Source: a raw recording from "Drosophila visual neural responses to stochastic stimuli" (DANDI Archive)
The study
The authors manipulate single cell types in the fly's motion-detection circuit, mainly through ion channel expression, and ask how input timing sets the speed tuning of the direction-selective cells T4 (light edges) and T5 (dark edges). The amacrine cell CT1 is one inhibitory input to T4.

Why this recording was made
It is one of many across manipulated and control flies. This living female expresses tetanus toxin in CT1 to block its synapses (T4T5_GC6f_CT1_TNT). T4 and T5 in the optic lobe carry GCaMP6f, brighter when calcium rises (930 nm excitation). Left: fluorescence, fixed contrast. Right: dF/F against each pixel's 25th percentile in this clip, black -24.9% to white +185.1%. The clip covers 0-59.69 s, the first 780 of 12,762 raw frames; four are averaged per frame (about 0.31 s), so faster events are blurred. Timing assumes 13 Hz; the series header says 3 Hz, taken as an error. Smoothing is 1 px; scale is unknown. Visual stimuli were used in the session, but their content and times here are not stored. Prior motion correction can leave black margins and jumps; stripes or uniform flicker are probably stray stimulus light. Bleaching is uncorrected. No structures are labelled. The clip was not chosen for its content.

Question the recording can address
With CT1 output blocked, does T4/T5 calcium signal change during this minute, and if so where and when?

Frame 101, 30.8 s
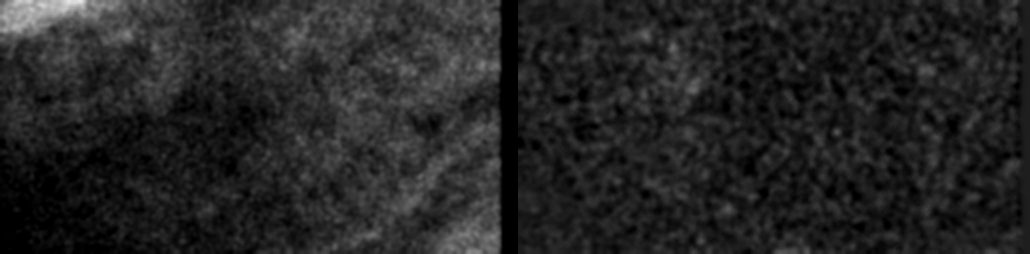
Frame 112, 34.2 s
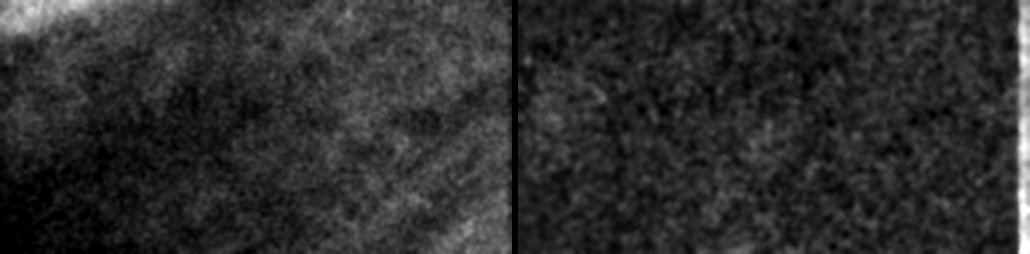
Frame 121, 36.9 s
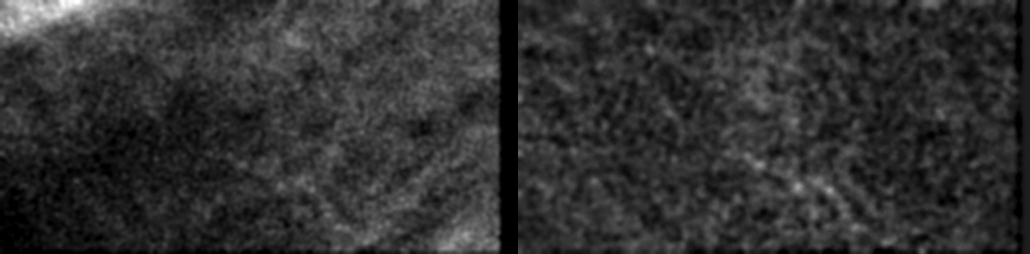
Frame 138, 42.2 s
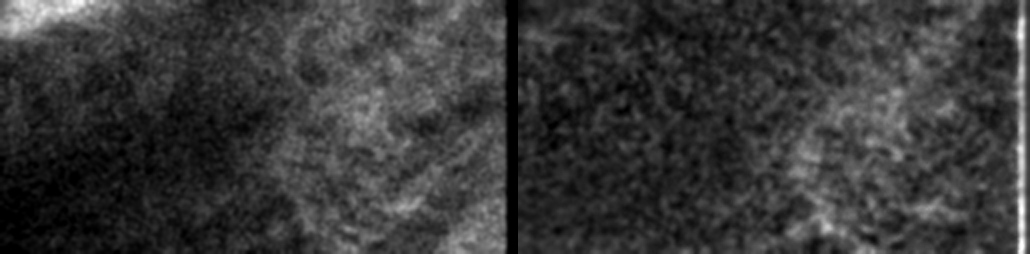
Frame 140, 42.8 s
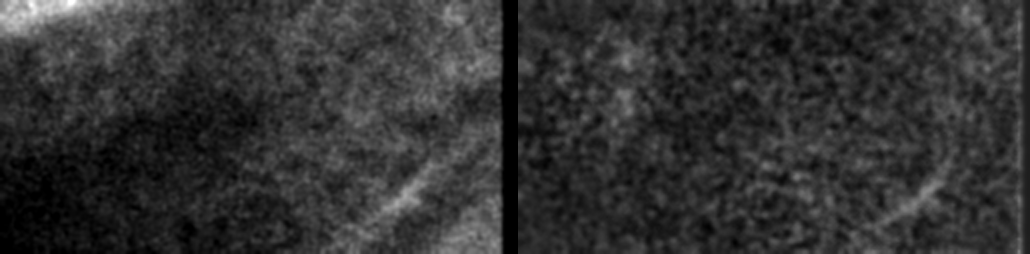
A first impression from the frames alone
Diffuse band and hooked neurite recur as one assembly. Seen: a diffuse patch along the border together with the hooked neurite appears at 28.9, 36.9 and 43.7 s, with a thinner neurite and weak patch at 44.6 s. The upper patch of 43.7 s also lies close to the patch of 40.9 s. The curved fibres of 9.8-10.2 s run along nearly the same path as the hooked neurite. Established: T4/T5 cells have fine dendritic arbors joined by thin neurites. Inference: the assembly could be one or a few cells' fine processes plus the neurite that serves them, with the two parts able to light separately (note 14). A tilted focal plane returning to one depth would also show both together.

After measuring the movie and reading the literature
Fly motion-cell patch and curved fibre flash together
In one fly brain recording, a thin curved nerve fibre brightened eight times in a minute, four of them in the same 0.3-second frame as a diffuse band beside it, so the two are linked but not a fixed unit, and whether they belong to the same cells is untested.

What could not be tested comes first: whether hook and band share cells (no single-cell label), whether a stimulus drove them (times not stored), which leads (four raw frames averaged), and depth (one plane).

T4 and T5 cells have fine arbors joined by thin fibres to their terminals and distant cell bodies. The question was whether a diffuse band and a hooked fibre in a CT1-silenced fly form a recurring active assembly.

Partly. Scored as a line minus its flanks, the hook lights eight times, most strongly at 43.7 s (z 6.5) and 38.5 s (z 5.2), the latter missed by the first reader; three of the eight are marginal. Four of eight coincide with a band event; leaving out the frame that defined the regions, three of seven do, against 0.39 expected (1 of 179 shifts). The link with the lower band is solid in this one fly: r=0.45 with pixels near the hook removed, 0.40 without the 43.7 s event, at most 1 of 201 displaced lines as high. The link with the upper patch is weak: it falls to 0.19 without that event, partial 0.13, while a right-hand region outside the assembly then gives 0.26.

It is not a fixed unit. Six of ten band events have no hook. At 41.5 and 44.6 s the hook appears with a right-hand patch by eye. The 40.9 s patch has no hook, and the 9.8-10.2 s fibres are not on the hook path after registration.

Could processing have made it? Averaging four frames could merge events up to 0.3 s apart, so 'same frame' is not 'simultaneous'. The one-minute excerpt of a 12,762-frame file limits the counts. Prior motion correction and the per-pixel baseline probably made the 9.8-10.2 s lines, but shifts and structure are ordinary at 38.5 and 43.7 s. A depth change is unlikely but not excluded: corner brightness and bundle contrast rise at some hook frames.

Two of five other movies, one CT1-blocked and one control, show a fibre lighting with a separate patch, specific against displaced lines (0 of 45, 0 of 64) but essentially one episode each. Nothing points to CT1 block as the cause; rates were not compared.

The favoured reading, inferred, is ordinary anatomy made visible by activity: neighbouring T4/T5 cells whose fibres run together. EM describes such bundles, holding several columns (PMC6797552). The main rival is separate cells with a common drive. The source paper was unreadable; its abstract does not mention this. It is a minor new case.

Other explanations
1. Separate cells driven by the same stimulus or input (about 27%). For: many patches light in frames 115-150; the right-hand region also correlates with the hook (0.26 without 142-144); dissociations are common. Against: the lower-band link stays at partial r 0.49, or 0.41 without 142-144, after removing right and left regions; displaced lines rarely match it. Untestable without stimulus times or labelled cells.

2. Depth change showing both together (about 10%). For: hook ridge follows slow vertical shift (r about -0.5 before detrending); the bottom-right corner is raised at 95, 126, 136 (z 2.4-3.3) and correlates at r 0.34; bundle contrast is high at 136 (z 5.1); structural match is lower at 93 (z -2.0) and 136 (-1.4). Against: detrended r with dy is -0.19; structural match is normal at 95, 121, 126, 143, 146 (z -0.4 to 0.9); upper-left tissue is flat (z -0.8 to 0.7 at all seven main hook frames); frame-to-frame shift is ordinary, with 146 the largest at 1.14 px against a 95th percentile of 2.4. One plane cannot exclude it.

3. Noise, glow or light flash, or a processing effect (about 3% for the main events; higher for frames with z under 3). Against: flank-subtracted line, dark region z 0.8 at 143.

4. One cell with a fixed arbor (within the best explanation; under 10%). Against: the dissociations and changing partners.

5. Caused by CT1 block: not supported, since a similar event occurs in 1 control fly; rates were not compared.

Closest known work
Nearest opened: PMC6797552 (passages), second optic chiasm by EM. Same: T4/T5 cell-body fibres and axons run in bundles and sheets, one bundle holding neurons of several columns, which would let one fibre position serve several patches. Differs: anatomy, no calcium. Left as new: only the sight of such a fibre and a diffuse band lighting in the same frame in bulk-labelled flies, in 4 of 8 hook events here.
PMC5582866 (passages), T4/T5 column-level calcium imaging. Same: local T4/T5 calcium responses. Differs: recorded in the lobula plate with known stimuli; the passages read do not report linking fibres.
PMC5047565 (not opened; abstract), axon-terminal calcium as a topographic map. Same: local T4/T5 patches. Differs: terminals, known stimuli.
PMC8769539 (not opened; abstract), T4/T5 population coding of motion patterns; the abstract does not mention fibres.

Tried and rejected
Depth and shift artefact: tested by structural correlation, upper-left brightness and edge, bundle contrast, corner brightness, frame shift and partial correlation; the exceptions are in rivals.
Upper patch as a firm part of the assembly: narrowed after a check.
Region overlap with the hook: tested and small (0.49 to 0.45).
Fibre position against patch position as a topographic map: clear events lie within 1.5 px of the template, weak ones scatter; no claim.
Timing order: zero-lag peak only.
First map-similarity summary gave NaN and was replaced.
rec_15983312 seed: no fibre event above 4 z; far correlation 0.28 within its null (95% 0.31).
Other-movie seeds and boxes were placed after seeing the maximum and event maps, so they show occurrence, not recurrence.

